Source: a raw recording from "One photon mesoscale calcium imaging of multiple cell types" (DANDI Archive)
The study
One-photon widefield imaging of mouse dorsal cortex with GCaMP6 in one neuron class: excitatory neurons (awake or anaesthetized), or PV, SOM or VIP inhibitory interneurons (awake). The collection was made so that cortex-wide activity can be compared across brain states and cell types.

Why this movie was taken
It is one recording of many, from awake mouse VIP13 with GCaMP6 in VIP interneurons; no stimulus or behaviour is recorded. It was not chosen for its content and may be uneventful. Both hemispheres are seen from above, front at the top. Left: raw fluorescence at 470 nm excitation, vessels dark. Right: 470 nm dF/F minus 395 nm (largely calcium-insensitive) dF/F, each against the pixel's median in this clip; -2.8% black, +6.2% white, brighter meaning more calcium. The signal is pooled; single cells are not resolved. Vessel-shaped changes and flicker outside the brain are residual blood or movement signals. Each wavelength was taken at 10 Hz; 3 raw frames are averaged per movie frame (0.3 s), giving 200 frames, 0 to 59.7 s, excerpted from a longer run. Smoothed 1.5 px, shrunk, rotated, possibly mirrored; no motion or bleaching correction. Scale not reliably recorded.

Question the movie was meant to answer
Does the pooled VIP-interneuron calcium signal vary across the dorsal cortex of an awake mouse, and if so where, when and how similarly in the two hemispheres?

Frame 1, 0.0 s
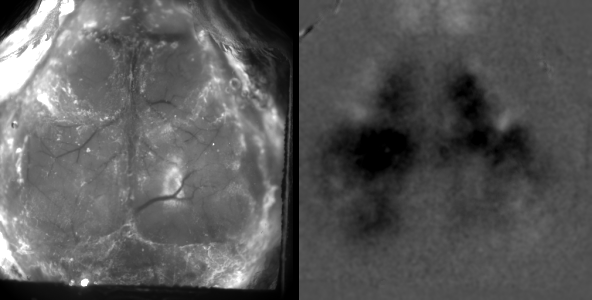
VIP interneurons across the dorsal cortex begin this clip in a patchy low-calcium state. They sit mostly in the upper layers and, in other studies, receive long-range cortical and cholinergic input (PMC8867699) and often become more active with arousal or locomotion. They mainly inhibit SOM interneurons, which releases pyramidal cells from inhibition, so a change in VIP activity can alter how strongly a local circuit responds. GCaMP6 brightens as calcium enters firing cells, and here it pools many cell bodies and processes. The recording asks whether this signal rises and falls together across areas and hemispheres in an awake mouse.

Both hemispheres lie either side of the dark midline vessels. Relative to each pixel's median, calcium is reduced in paired frontal, probably motor, strips and in more posterior lateral cortex, probably somatosensory. The lateral deficit is broad and deep in one hemisphere but smaller and broken up in the other, so the pattern is bilateral but unequal. Medial and most posterior cortex stay near their medians, apart from a weaker dip behind the stronger lateral patch. These dips mean less calcium than is typical for the clip, not silence. They probably reflect a lull in VIP firing: the 470 nm signal itself is down there by about 1.7% while the implied blood-tracking reference is near its median, so blood is an unlikely cause. One frame cannot show whether activity is falling or recovering.

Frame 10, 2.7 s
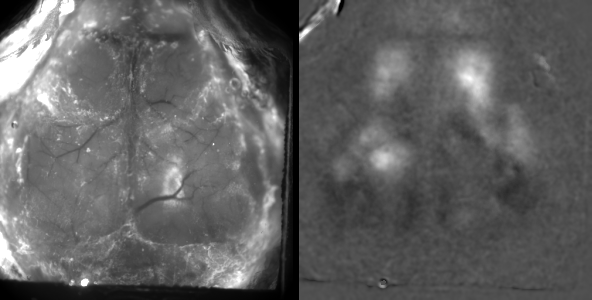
VIP interneurons come out of the opening lull region by region, frontal cortex first. Both frontal, probably motor, patches cross from below to above their medians within 0.6 s and climb, after a brief sag, to a maximum near 2.1 s. The patch is about twice as strong in the hemisphere whose lateral dip was shallower. More posterior lateral cortex stays low until 2.4 s, even as small lateral-edge patches brighten on both sides. Calcium then rises within 0.3 s in one probable somatosensory focus, in the hemisphere that had the deeper dip, where a faint spot had appeared at 1.5 s. The matching site opposite only returns towards its median.

The frontal populations therefore probably share a bilateral drive, while the sensory focus receives more one-sided input. Flicker outside the brain grows at 2.4–2.7 s, suggesting that the mouse moved; touch or movement feedback could recruit that focus, though motion may add to the signal. The frontal rise began about two seconds earlier, so this movement alone does not explain it.

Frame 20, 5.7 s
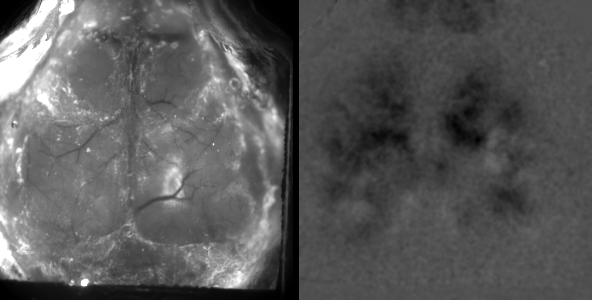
VIP interneurons pass activity from frontal to lateral cortex, then fall into a new bilateral lull. Frontal, probably motor, calcium fades first, more slowly in the hemisphere where it had been stronger, while paired dips open just behind it by 3.3 s. The one-sided sensory focus also weakens, but lateral cortex opposite rises from 3.6 s and peaks at 4.2–4.5 s, when the first side rebounds as two patches. Sensory recruitment is therefore bilateral but staggered, so my one-sided input reading was too strong. Flicker outside the brain has largely subsided by then, making a motion artefact less likely; delayed movement feedback or spread between connected areas remains possible.

By 5.7 s lateral calcium has faded, and the paired dips have spread forward and, on the first side, sideways. Less excitatory or arousal-related drive probably contributes. Delayed blood inflow does not explain the 5.7 s dips, because the implied reference is slightly raised there. Paired patches ahead of cortex, probably the olfactory bulbs, darken from 3.6 s with almost no change in the reference, so they probably report falling calcium in the bulbs' own VIP-expressing interneurons (weak VIP labelling is reported in some bulb interneurons, PMC11379389) rather than blood.

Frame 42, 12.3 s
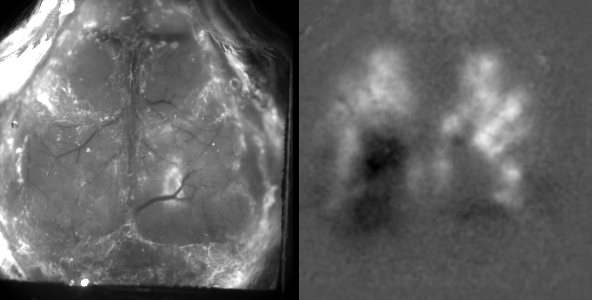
VIP interneurons leave the lull through two activity patterns, first focal and nearly mirror-symmetric, then broad and unequal. After frontal dips deepen at 6.9 s, calcium rises by 7.8 s in paired medial frontal, midline (probably retrosplenial) and lateral sites. By 9.0 s it forms compact frontal and lateral pairs, suggesting commissural or shared subcortical drive. Flicker at the window edge then suggests movement, but the rise was already under way.

Most of these foci fade by 10.2 s, leaving one probable sensorimotor focus in the hemisphere crossed by the thick posterior vessel, where calcium had been low at 9.0 s. From 11.1 to 12.3 s, frontal cortex brightens broadly on both sides with little outside flicker, perhaps as arousal or motor-related input recruits VIP cells. That vessel-bearing hemisphere also lights up laterally, while the other keeps a deep central-to-posterior dip, so any global drive is locally gated. A strong bilateral rise could favour disinhibition of frontal pyramidal cells, although uneven blood correction may exaggerate the dip.

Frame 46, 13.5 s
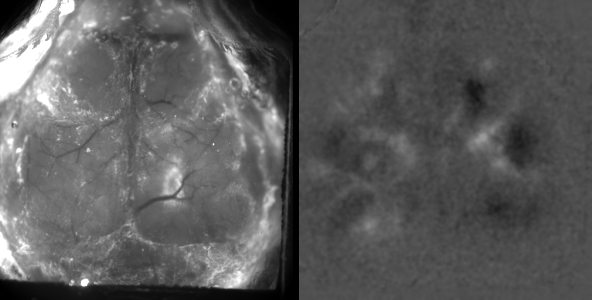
VIP interneurons carry the unequal activation into a brief, nearly mirror-symmetric peak, then shut down across most of the dorsal cortex within a second. By 12.6 s the lagging hemisphere's deep dip has largely filled, and both sides share frontal, medial and lateral bands around a less active central-posterior zone. The earlier "local gating" therefore looks more like a delay than a lasting block, and so quick a recovery is hard to explain by blood alone. The vessel-bearing hemisphere remains stronger, especially in probable sensorimotor cortex. Flicker outside the brain at the peak suggests movement, which may add input or artefact to a rise already under way.

From 12.9 s most bands fade together, probably because a shared drive ends and calcium is cleared. A small central focus on the lagging side peaks at 12.9 s and is almost gone by 13.5 s, when a weak posterior patch, probably visual cortex, has risen behind it. Frontal and lateral dips open and deepen in the vessel-bearing hemisphere, beside a lingering sensorimotor band. Renewed SOM inhibition of VIP cells could contribute, but delayed blood inflow after the stronger activation is equally plausible: the implied reference falls by about 0.5% there.

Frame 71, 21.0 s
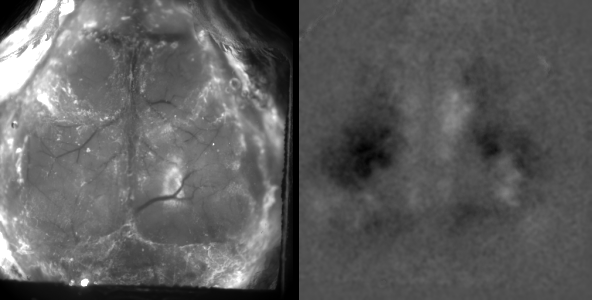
VIP interneurons do not stay shut down: activity moves between medial, lateral and posterior midline cortex while the frontal populations stay low for about six seconds. By 14.7 s, frontal dips flank the midline, deeper in the vessel-bearing hemisphere. Calcium then rises just behind them in near-mirror medial sensorimotor foci (peak about 15.6 s, stronger and earlier opposite the vessel, where a posterior-lateral streak also lights up), probably through commissural or shared thalamic input. At 17.4–17.7 s the vessel-bearing side carries a strong medial-to-lateral band; the other has a weaker band and, at 17.4 s, a compact dip beside its earlier focus. Activity then weakens into an arch, and by 19.8 s paired posterior midline streaks, probably retrosplenial, brighten as lateral cortex darkens.

By 21.0 s the frontal dips have largely filled and medial frontal strips are raised, more in the vessel-bearing hemisphere, while the opposite lateral cortex falls deeply. This regional turnover argues against one global arousal drive. Delayed blood inflow does not explain the dips at 14.7 or 20.4 s: the implied reference is raised there, so withdrawn input or SOM inhibition is likelier, although subtracting that raised reference adds to their depth. Edge flicker at 17.7–18.6 s suggests movement, but the medial foci preceded it.

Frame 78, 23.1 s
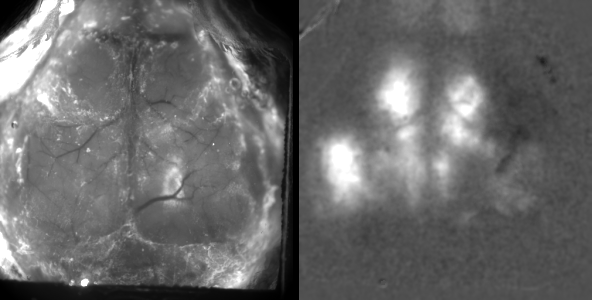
VIP interneurons leave the lateral lull in a staged, bilateral recruitment that ends with the strongest lateral response in the hemisphere lacking the thick posterior vessel. Lateral dips first become more alike as the vessel-bearing side deepens, and by 22.2 s oblique frontal bands and paired posterior midline strips, probably retrosplenial, have brightened around them. The dips then shrink, and between 22.5 and 23.1 s calcium surges in paired frontal, probably motor, foci and in one lateral, probably somatosensory, patch at the outer side of the former deep dip. The opposite lateral cortex only edges above its median, so the earlier bias toward the vessel-bearing hemisphere was not fixed.

Commissural or shared subcortical input probably links the frontal pair, with additional one-sided sensory drive. Edge signals appear faintly by 22.2 s and sharpen by 23.1 s, suggesting movement that could supply this drive or add artefact, although early frontal brightening came first. So fast a surge is hard to attribute to blood alone, but the dark vessel-shaped streak in the weaker lateral cortex is probably residual blood signal.

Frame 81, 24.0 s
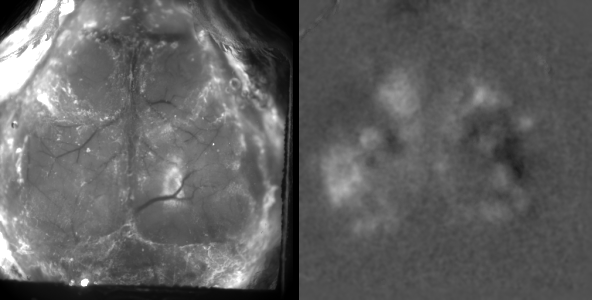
VIP interneurons end the surge almost as quickly as it began: the main foci fade where they are rather than spreading, as expected if a shared drive stops and calcium is cleared. Both frontal patches and the strong lateral patch are already weaker at 23.4 s, while a faint sensorimotor band beside the midline briefly holds or strengthens. Edge signals have mostly gone by then, so any movement was probably brief.

The shutdown is unequal. Frontal cortex in the vessel-bearing hemisphere empties faster, leaving a small outer remnant by 24.0 s, whereas the opposite frontal and lateral populations stay above their medians. A lateral dip opens in the vessel-bearing side at 23.4 s and extends backward. By 24.0 s smaller dips flank a compact focus on the other side, and weak posterior-lateral patches persist on both.

Withdrawn input or SOM inhibition could produce these dips. Delayed blood inflow probably contributes in the vessel-bearing hemisphere, since the deepest part is elongated near the earlier vessel-shaped streak and the implied reference falls there by 0.7% at 23.4 s and 0.4% at 24.0 s.

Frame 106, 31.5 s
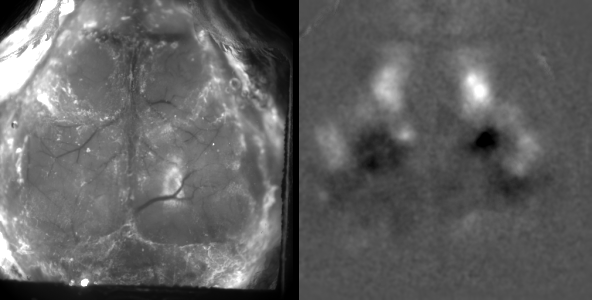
VIP interneurons turn over region by region, then converge on strong, nearly mirror-symmetric frontal, probably motor, activation. Lateral dips become bilateral by 25.2 s but stay deeper on the vessel-bearing side. By 27.6 s, that side gains sensorimotor and lateral foci, while the other combines an oblique frontal-to-lateral band and a posterior-lateral patch with a sharp central dip. At 28.5 s paired posterior patches, probably visual and larger opposite the vessel, light up together with medial sensorimotor foci and midline strips, probably retrosplenial. These fade by 29.1 s as lateral dips deepen on both sides; the medial foci then re-ignite and peak near 30.6 s.

By 31.5 s the medial foci have faded to a small remnant on one side, while the frontal populations have surged and lateral patches have risen. This switch suggests shared or commissural frontal drive rather than uniform arousal. Paired central dips behind the frontal foci could reflect competing inhibition or withdrawn input. Faint edge signals allow movement. Delayed blood inflow may deepen one side's dip at 29.7 s, where the implied reference falls, but not the 31.5 s pair, where it is raised.

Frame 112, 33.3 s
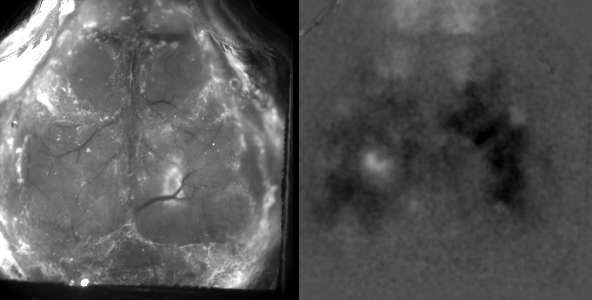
VIP interneurons end the symmetric frontal activation and enter a broad lull, except for one new focus in the hemisphere without the thick posterior vessel. The frontal pair declines together, slowly until 32.7 s and then sharply, as expected if a shared drive is withdrawn. Meanwhile the central dips lengthen into paired outward arcs by 32.1 s. Lateral patches fade, briefly recover on both sides at 32.7 s and fade again, so lateral and frontal populations are not simply locked together.

The new focus, probably somatosensory, starts as a small spot at 32.7 s inside that side's former dip and strengthens through 33.3 s. So quick and local a reversal favours focal excitatory input, perhaps touch, over blood alone; faint edge signals at 33.0–33.3 s allow movement, but the spot came first. The vessel-bearing side has no matching focus: its dip spreads forward and laterally. Delayed blood inflow may deepen it, since it contains a narrow, vessel-like bar.

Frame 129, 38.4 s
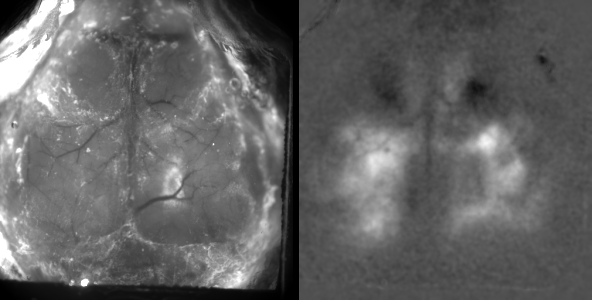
VIP interneurons climb out of the lull in two bouts, first a narrow bilateral band, then a broad sensory activation that largely spares frontal cortex. As the one-sided somatosensory focus weakens around 33.9–34.2 s, the vessel-bearing side's dip reaches its deepest. A medial focus appears beside that dip by 35.1 s, and by 36.0 s it has become an oblique medial-to-lateral band, matched opposite by a compact sensorimotor focus and a posterior-lateral patch. The bands fade by 37.5 s, leaving faint paired posterior spots, probably visual cortex.

By 38.4 s calcium has surged from sensorimotor to posterior cortex, as a continuous field in the hemisphere lacking the vessel and an arc around a quieter centre in the other. Shared thalamic or neuromodulatory input could drive this, while paired frontal dips argue against uniform arousal. Edge signals at 35.7 s and continuously from 37.8 s, just before the surge, suggest movement that could supply input or artefact. Blood contributed to the deep dips at 33.9 and 36.3 s, when the implied reference falls by up to 0.8%. The probable olfactory bulbs darken at 37.5 s without a reference change, so that is probably a bulb calcium fall.

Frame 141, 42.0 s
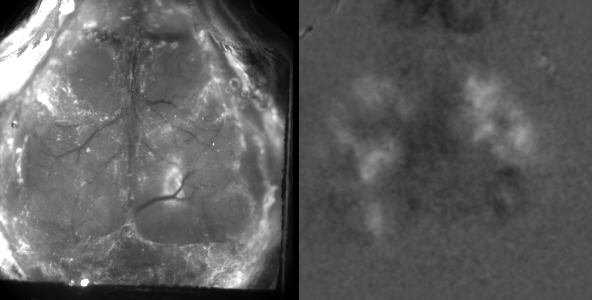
VIP interneurons break up the broad sensory activation differently on the two sides, giving the least symmetric spell so far, then shift toward frontal and lateral cortex in both hemispheres. In the hemisphere lacking the thick posterior vessel, the field retracts backward to a posterior focus, probably visual cortex, which peaks at 40.2–40.5 s and is faint by 42.0 s. The vessel-bearing side gains a frontal-to-lateral arc by 39.6 s and loses its posterior arm after 40.2 s; a compact lateral focus peaks near 41.1 s. By 42.0 s it holds an oblique frontal-to-lateral band, while the other side has only weaker frontal and sensorimotor patches and midline cortex is low.

This probably reflects separate inputs outlasting an initially shared drive: sustained visual input on one side, motor or touch-related input on the other. Edge signals persist to 41.4 s, consistent with a longer movement that could supply input or artefact. The probable olfactory bulbs darken strongly from 39.6 to 41.4 s, by over 2% against about 0.5% in the implied reference, so this is probably mainly a bulb calcium fall accompanying the movement, not a sign of blood inflow into cortex.

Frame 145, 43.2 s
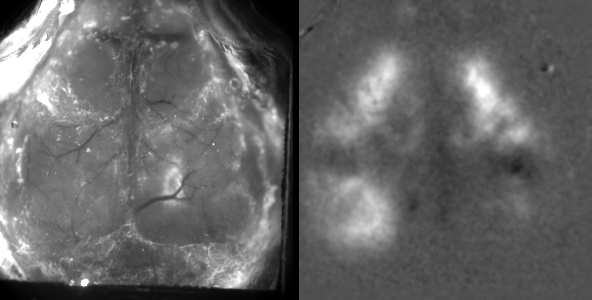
VIP interneurons now join a nearly mirror-symmetric frontal activation while posterior activity stays strongly one-sided. At 42.3 s frontal, probably motor, calcium has barely changed, but the sensorimotor focus in the hemisphere lacking the thick vessel fades as a posterior streak strengthens. Both frontal populations sharpen by 42.6 s and lengthen into oblique bands that are still climbing at 43.2 s, so the motor-related drive I assigned to one side is probably shared or commissural.

The posterior population, probably visual cortex, surges within 0.3 s to a ring at 42.9 s, then its front rim eases. The stronger rim may mean that surrounding visual areas are recruited more than the centre, which is a guess. Opposite, only a faint patch rises behind a deepening compact lateral dip, so posterior input or local inhibition differs between sides.

Edge signals at 42.6 s allow movement, but the posterior streak came first. The implied reference is near its median in the compact lateral dip at 43.2 s, so neither the surge, which is too fast and local, nor this dip looks like a blood signal. The probable olfactory bulbs recover to about their medians.

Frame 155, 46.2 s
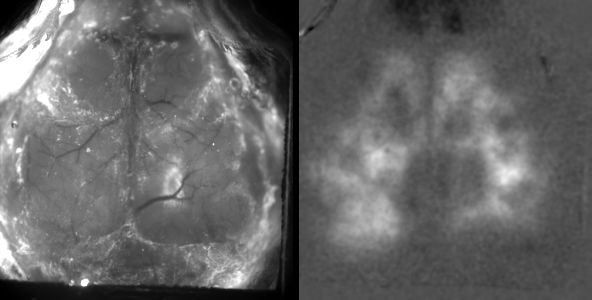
VIP interneurons pass activity from frontal cortex to sensorimotor and posterior cortex over three seconds. The frontal, probably motor, bands peak near 43.8 s, higher on the vessel-bearing side. They then fade, rebound together at 45.3 s and are only diffuse by 46.2 s, so their shared drive weakens in at least two pulses rather than smoothly.

On the vessel-bearing side, the compact lateral dip fills by 43.8 s. Activity extends backward along the band by 44.7 s, then becomes an arc with a strong lateral focus and a posterior arm by 46.2 s. Opposite, a sensorimotor focus surges after 45.6 s, and the posterior, probably visual, population drops, rebounds at 44.7 s, dips and recovers. Its input is therefore intermittent rather than sustained, and posterior recruitment is again bilateral though unequal, much as at 38.4 s.

Midline, probably retrosplenial, cortex dips from about 44.1 to 45.6 s, then recovers. Edge signals at 45.6–46.2 s allow movement-related input or artefact in the late surge, but the 45.3 s frontal rebound came first. The probable olfactory bulbs darken from 45.0 s, around the time of this movement, as in the earlier long movement.

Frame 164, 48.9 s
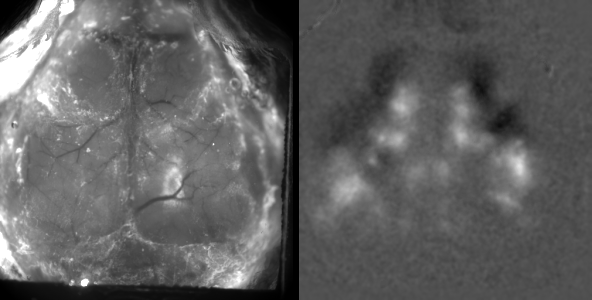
VIP interneurons let the broad activation collapse within about a second, then switch to a sharper, nearly mirror-symmetric pattern that partly inverts it. The lateral, probably somatosensory, focus on the vessel-bearing side peaks at 46.8 s as the opposite sensorimotor focus fades. By 47.4 s mainly weak posterior and lateral activity remains, so the late sensory surge was brief.

From 48.0 s paired medial foci emerge, then strengthen by 48.6–48.9 s into two-part columns in cortex that had been close to its median at 47.1 s. Frontal-lateral cortex meanwhile dips on both sides, more deeply in the vessel-bearing hemisphere. That side keeps its lateral focus; the opposite one grows by 48.9 s, alongside faint posterior midline spots, probably retrosplenial.

Shared thalamic or commissural input probably drives the medial pair, while withdrawn input or SOM inhibition may quiet their neighbours. Edge signals fade as the foci rise, making motion artefact unlikely. The implied reference is raised by about half a percent in the frontal-lateral dips at 48.9 s, so delayed blood inflow does not explain them. The probable olfactory bulbs recover meanwhile.

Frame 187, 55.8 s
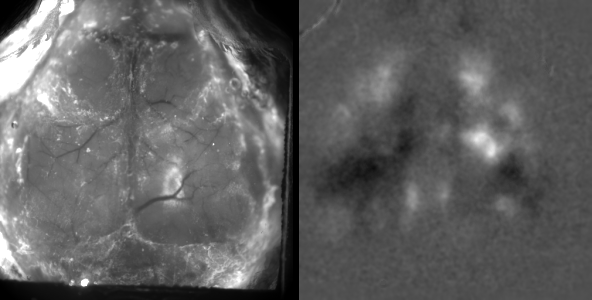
VIP interneurons swap the medial pattern for a frontal-lateral one, build a broad sensory activation, then shut down and restart unequally. By 50.1 s the paired medial columns have faded and frontal bands have replaced the dips beside them. Medial dips open where the columns were by 51.3 s. Around them, by 52.2 s, activity forms a frontal-to-posterior arc on the vessel-bearing side and a posterior field opposite, resembling 38.4 and 46.2 s but with more frontal recruitment. Edge signals at 50.7 s and weakly to 52.2 s suggest movement, which may add input or artefact.

By 53.4 s most activity has collapsed and the vessel-bearing medial dip is deep. The implied reference is raised there by about 0.8%, so withdrawn input or SOM inhibition is likelier than blood inflow; the probable olfactory bulbs darken from 51.6 to about 54 s. A brief rebound follows at 54.0 s, in sensorimotor cortex opposite and in lateral cortex on the vessel-bearing side.

At the former dip's rear edge, a small medial focus strengthens from 54.6 s and gives way to a strong sensorimotor one just lateral to it by 55.8 s, with paired frontal and retrosplenial activity. The opposite hemisphere instead deepens a lateral dip, so shared drive probably combines with one-sided sensorimotor input.

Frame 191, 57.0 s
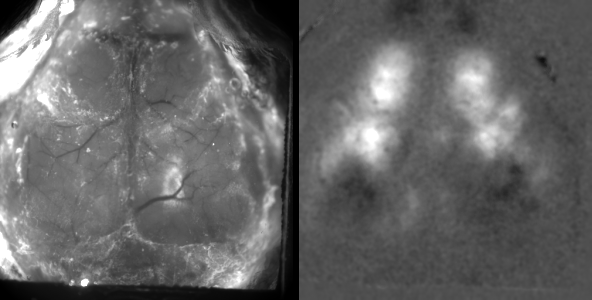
VIP interneurons turn the one-sided restart into strong, nearly mirror-symmetric frontal and sensorimotor activation, now slightly stronger in the hemisphere lacking the thick vessel. There, frontal, probably motor, calcium surges between 56.1 and 56.4 s and then plateaus. Sensorimotor cortex rises at the front of the former dip from 56.4 s and sharpens into a compact focus by 57.0 s; the opposite, earlier focus eases at 56.4 s, then climbs again with it and joins a frontal-to-lateral chain. Sensorimotor input was therefore staggered rather than truly one-sided. Callosal conduction takes only tens of milliseconds, so this lag of over half a second suggests sequential motor- or touch-related recruitment instead.

Paired retrosplenial streaks and a small posterior focus brighten at 56.1 s, then fade, so midline and frontal populations again part ways. The dips retreat into paired zones behind the active cortex and become shallower. The implied reference is close to its median in them at 57.0 s, so blood contributes little. Edge signals sharpen only at 57.0 s, too late for that movement to explain the surge.

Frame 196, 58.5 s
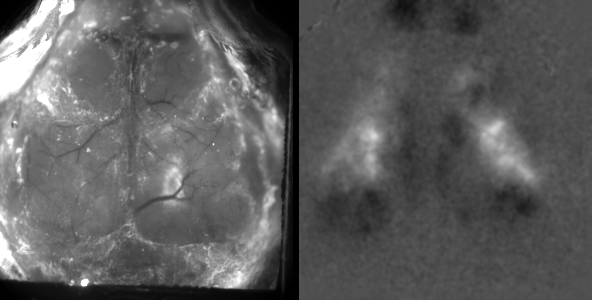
VIP interneurons hand the activation from frontal to sensorimotor cortex on both sides. Frontal, probably motor, calcium falls from 57.3 s, faster in the hemisphere lacking the thick vessel, and is almost gone by 58.5 s. Sensorimotor calcium instead broadens and peaks near 57.3 s on that side. Its strongest part then moves backward, while the vessel-bearing side extends backward and laterally to a focus at 57.9 s. That side fades more slowly, so the balance between hemispheres reverses again.

In other studies, motor cortex excites VIP cells in somatosensory cortex (PMC8867699), but synaptic delays are far shorter than this lag. Movement feedback or sequential input is therefore more likely; the edge signals at 57.0 s, mostly gone by 57.3 s, fit a brief movement.

The posterior dips partly fill, then deepen from 58.2 s as medial dips open. Withdrawn input probably contributes. Blood inflow may add a little in the hemisphere lacking the vessel, where the implied reference falls by 0.3% at 58.5 s, but not in the other, where it is unchanged.

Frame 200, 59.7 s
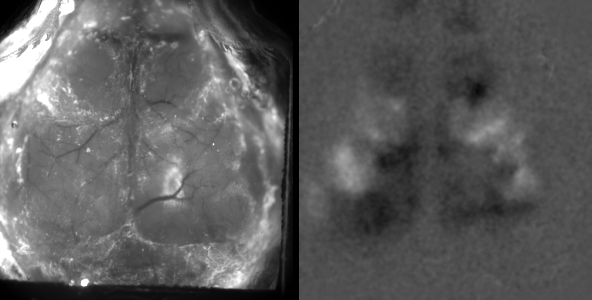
VIP interneurons split the paired sensorimotor activation into medial and lateral parts on both sides as the frontal dip deepens, chiefly in the vessel-bearing hemisphere. Both sensorimotor fields fade through 59.1 s. Opposite the vessel, activity shifts outward into a lateral, probably somatosensory, focus by 59.4 s, leaving a weaker medial patch. The vessel-bearing band also breaks up: its lateral end brightens at 59.4 s, then eases as an oblique medial streak sharpens by 59.7 s. Sequential sensory or motor-related input probably recruits neighbouring populations as the earlier drive wanes.

The compact frontal dip is deepest at 59.4 s. The implied reference is raised by 0.4–0.7% across the vessel-bearing side's dips at 59.1–59.7 s, so delayed blood inflow is not the cause; withdrawn input or SOM inhibition could be. The narrow posterior dip on that side may be partly vascular. Edge signals stay faint, making movement artefact unlikely.

Across this clip, VIP calcium varies by region within seconds, often bilaterally, but its timing and strength differ between hemispheres.

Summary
VIP interneurons pool local cortical, thalamic and neuromodulatory input and, in other studies, mainly inhibit SOM cells, thereby disinhibiting pyramidal cells (PMC8867699). Here their calcium turned over by region within about a second. From an uneven lull (0 s), frontal, probably motor, cortex rose first (2.1 s), then lateral cortex on both sides (4.2 s). A broad bilateral peak at 12.6 s collapsed within a second. One-sided lateral surges followed at 23.1 and 33.3 s, the second inside a broad lull, with paired posterior and medial activity at 28.5 s and paired frontal activation at 31.5 s between them. Sensorimotor-to-posterior activations at 38.4, 46.2 and 52.2 s alternated with frontal bands and, at 48.9 s, paired medial columns. The final bout passed from frontal to sensorimotor cortex (57.0–58.5 s), then split into medial and lateral parts by 59.7 s. Shared or commissural drive plus local input probably explains this. Withdrawn input or SOM inhibition probably explains most dips; delayed blood inflow fits only some (13.5, 23.4, 33.3–33.9 and 36.3 s), because the implied blood-tracking reference is near or above its median in most others.

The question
The movie largely answers it for this clip. The corrected VIP signal varies clearly across dorsal cortex and over time, most strongly in frontal, sensorimotor and lateral cortex, with weaker midline and intermittent posterior activity. The hemispheres usually share a pattern: left-right pattern correlation has a median of 0.57, against about zero for mismatched times, and reaches 0.92 at 57.0 s. Matching sites correlate best without delay at the 0.3 s resolution, most closely in frontal (0.88) and medial sensorimotor (0.81) cortex and least in lateral cortex (0.55). They also diverge: correlation falls to about zero at 39.6–41.4 s, the lateral dip is deeper on one side at 21.0 s, and only one side has a focus at 33.3 s. Neither hemisphere always leads. Behaviour and area borders remain unknown, and the reference only approximates blood.

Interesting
1. Medial sensorimotor and frontal-lateral populations can oppose each other: columns at 48.9 s sit beside frontal-lateral dips, and by 50.1–51.3 s the pattern has reversed. This is an episode, not a rule, since the same two zones correlate weakly and positively over the whole clip (0.37). Competing networks or mutual inhibition could act briefly. Moderately sure of the pattern, unsure of the cause. Test: correlate regions over the full run, and image SOM cells too.

2. Matching sites sometimes activate over half a second apart, with the leading side changing (3.6–4.2 s, 55.8–57.0 s), although zero lag is typical. This is too slow for callosal conduction alone, so sequential limb or whisker use is possible. Moderately sure. Test: film the body, compute lags from the 10 Hz data, and silence one side.

3. Frontal activity precedes sensory activity in several bouts (2.1–4.2, 43.8–46.2, 57.0–58.5 s), but not at 38.4 s. Motor preparation followed by movement feedback is a guess; low confidence from few events. Test: align many bouts to movement onset and silence motor cortex.

4. The probable olfactory bulbs darken by over 2% around the longer or repeated edge-signal episodes (39.6–41.4, 46.8–47.1, 51.6–53.4 s) with little change in the reference, so bulb VIP cells may quieten when the mouse moves or sniffs. Fairly sure it is not mainly blood, unsure of the cell source. Test: record breathing and label the bulb cells.

